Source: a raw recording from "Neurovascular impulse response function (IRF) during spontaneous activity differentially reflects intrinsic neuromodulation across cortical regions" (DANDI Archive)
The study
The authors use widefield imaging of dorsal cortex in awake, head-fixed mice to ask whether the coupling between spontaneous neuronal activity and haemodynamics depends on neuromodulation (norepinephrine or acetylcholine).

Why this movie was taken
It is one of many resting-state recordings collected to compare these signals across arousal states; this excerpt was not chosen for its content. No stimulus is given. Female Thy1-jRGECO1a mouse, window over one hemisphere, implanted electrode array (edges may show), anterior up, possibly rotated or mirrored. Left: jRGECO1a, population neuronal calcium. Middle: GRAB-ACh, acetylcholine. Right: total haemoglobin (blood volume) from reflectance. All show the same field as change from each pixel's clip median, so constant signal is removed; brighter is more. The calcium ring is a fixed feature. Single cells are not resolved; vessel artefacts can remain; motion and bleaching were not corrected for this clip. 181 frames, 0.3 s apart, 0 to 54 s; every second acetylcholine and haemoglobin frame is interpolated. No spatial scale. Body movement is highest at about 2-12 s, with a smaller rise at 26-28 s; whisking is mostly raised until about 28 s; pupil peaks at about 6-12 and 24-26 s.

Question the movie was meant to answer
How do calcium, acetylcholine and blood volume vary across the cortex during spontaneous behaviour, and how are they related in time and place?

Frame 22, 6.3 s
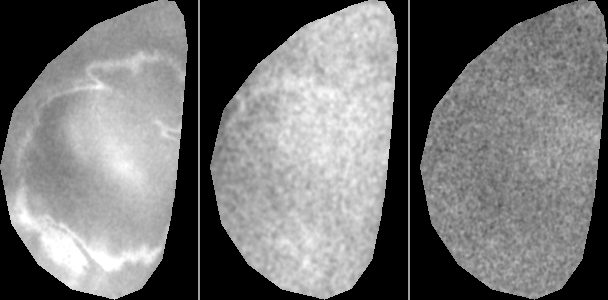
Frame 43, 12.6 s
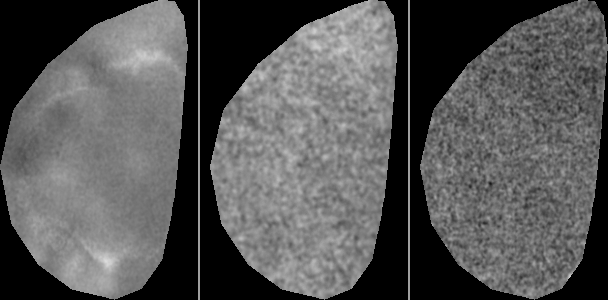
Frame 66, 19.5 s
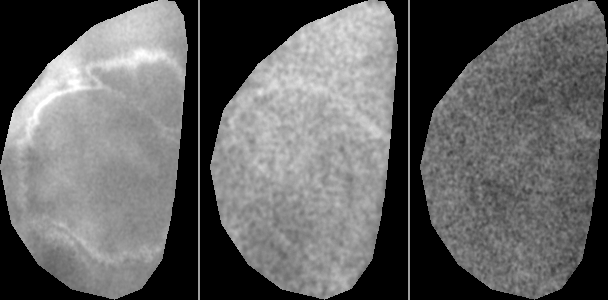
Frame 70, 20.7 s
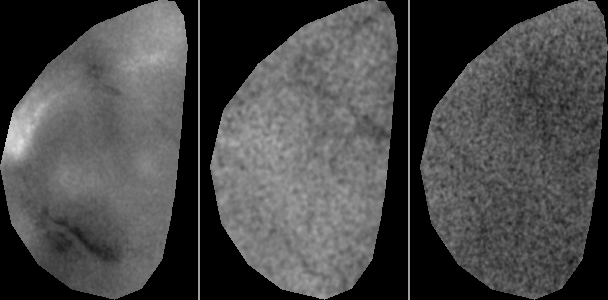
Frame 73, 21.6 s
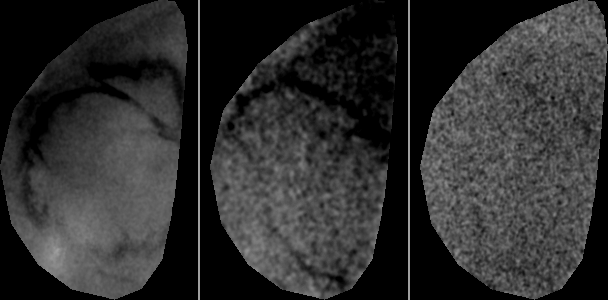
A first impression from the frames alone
Broad flares at high acetylcholine precede falling blood volume; flares at low or middling acetylcholine precede filling. Seen in frames and notes: the broad calcium peaks at 6.6 and 10.8 s coincide with the highest acetylcholine, and blood volume keeps falling to a low at 13.2 s. The flare at 23.1 s comes while acetylcholine is still low, and posterior blood volume peaks at 24.0 s. The flares at 46.2-48.0 s have lower overall acetylcholine, although it is raised posteriorly at 46.2 s, and blood volume reaches its clip maximum at 47.4-49.2 s. Inference: the modulatory state when neurons fire may set the sign of the field-wide vascular response, which is sharper than the half-versus-half comparison in the summary. Norepinephrine, movement, or vessels already being constricted could equally be the variable. There are only about four events, and movement is confounded with acetylcholine.

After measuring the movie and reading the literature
Blood volume falls after movement-linked cortical flares
In two short recordings of one awake mouse, all 6 bursts of cortical activity that came with high acetylcholine were followed by a small cortex-wide drop in blood volume, but 5 of the 11 other bursts were too, and whisking sorted the bursts at least as well as acetylcholine, so a general arousal effect is more likely than acetylcholine reversing the vessels' response.

The first reader proposed that calcium flares at high acetylcholine precede falling blood volume and other flares precede filling. Only the first half holds, and only in this mouse. Across its two movies, 6 of 6 high-acetylcholine flares are followed by field-wide falls of 0.3-0.8 uM, but 5 of 11 other flares are too. The contrast depends on the cut: Fisher p ranges from 0.04 to 0.30. The 46 s flare is genuine filling; the 23.1 s flare is not a fair example, because blood volume rose by about 1 uM before it.

Tests against the interpretation come first. Whisking sorts the flares better: 8 of 8 with high whisking fall, 6 of 9 with low whisking rise. With whisking removed, acetylcholine is no longer significant (r=-0.34, p=0.22), whereas whisking keeps -0.52 given acetylcholine. The relation is not significant in any of three other acetylcholine mice (pooled r=-0.26, p=0.23) or in the norepinephrine movie. Two of those mice have acetylcholine signals locked locally to haemoglobin at zero lag, so they are weak tests.

What does firing do locally? With the field mean removed, local calcium predicts local filling 1.2 s later in 6 of 6 movies, in both high- and low-sensor thirds, using measured haemoglobin frames only. An interaction between calcium and acetylcholine is not significant in this mouse. This favours a cortex-wide fall added to ordinary local coupling over a reversed response. Single flares are less clear: active patches lost less blood than quiet ones in 4 of 6 high-acetylcholine flares, only 1 of 3 in the main movie, and active patches still fell in all six. Local correlation is slightly lower at high sensor level in 5 of 6 movies, never significantly. In the 46 s flare the region richest in acetylcholine filled most.

Seen: the field-wide falls, their link to whisking and acetylcholine in one mouse, and positive local coupling. Untested: cause, vasoconstriction and norepinephrine. Reflectance changes from movement are not excluded, and movement is available only in 2-s averages.

The principle is known. The dataset abstract reports that calcium fails as a predictor at high arousal, that calcium plus norepinephrine succeeds, and names vasoconstriction. The nearest paper opened, PMC4922613, splits haemodynamics into a local and a pupil-linked global part. What is left as new is a small tally of flares sorted by acetylcholine; the source's full text could not be opened, so even that may be there. Many runs with frame-rate movement, norepinephrine-sensor and mutant-sensor mice would settle it.

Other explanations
1. State reverses the sign of the vascular response to firing (first reader): about 10%. For: 6/6 high-ACh flares fall, hot tiles included. Against: positive local coupling at high ACh; no interaction; 5 of 11 low-ACh flares also fall.
2. ACh itself drives the field-wide fall: about 7%. For: lag of 0.6-1.8 s; residual -0.34 to -0.49. Against: not significant given whisking; not repeated in other mice; nicotinic cholinergic input described as dilating (PMC10941616, abstract only).
3. Artefact as main cause: about 12%. GRAB follows calcium at zero lag, r=0.78, and jRGECO1a supplies 3-9% of the 470-nm signal on this group's instrument. GRAB is locally locked to HbT at zero lag in rec_16137732 (0.68) and rec_16137727 (0.90), so their ACh is untrustworthy. Against: 0.06 and 0.16 in Thy1_260; whisking sorts flares without using GRAB. Motion-induced reflectance change in HbT is not excluded, since falls follow movement.
4. Mean reversion or already altered vessel tone: about 5%. ACh still gives r=-0.61 given starting HbT; explains the 23.1 s case.
5. Chance, with few flares, one mouse and post hoc cuts: about 6%.

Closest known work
Nearest of all: the source abstract (record, opened; no PMC id): same dataset, calcium plus NE-linked constriction. Different: NE not ACh, regression not sorted flares.
Nearest paper opened: PMC4922613: awake mouse visual cortex haemodynamics = local component + large global one tied to pupil, noradrenergic tone suggested. Same local/global split. Different: no calcium or ACh, visual stimulation, no flare sorting.
PMC10352318 (opened): arousal-linked constriction hides positive coupling; neonatal, evoked, on waking.
PMC10923894 (opened): NE and serotonin affect functional hyperaemia; discusses global NE constriction redistributing flow to active areas; evoked, two-photon.
PMC7758068 (opened): blood volume varies with sleep and waking; constriction on waking.
PMC11177117 (opened): jRGECO1a + GRAB-ACh + HbT instrument and crosstalk.
PMC10238096 (abstract only): cholinergic and noradrenergic axons both track arousal and movement.
Left as new: only the tally of spontaneous flares sorted by ACh, in one mouse.

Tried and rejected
Sign reversal by interaction: unsupported in this mouse. Calcium size as sorter: r about 0. Starting HbT as cause: effect remains. Zero-lag haemoglobin contamination in Thy1_260: too small. Interpolated HbT frames as cause: results hold on measured frames alone. ACh as independent predictor: not established. A check returned no output and was rerun as a check. In the 17-flare list I added 22.5 and 24.3 s of rec_16137766 by eye to the detected peaks.
Tests needed but impossible here: frame-rate movement, norepinephrine in the same mouse, mutant-sensor control, adrenergic blockade, more runs, matched ACh at equal movement.
Processing: per-pixel median subtraction cannot create before/after differences. The 54-s excerpt limits the flares and can make slow trends look like events. Field averaging hides local responses, hence the tile analysis. Haemoglobin correction of fluorescence could couple channels at zero lag, but local calcium-HbT peaks at 0.9-1.2 s. Subsampling can alias heartbeat or breathing into HbT.

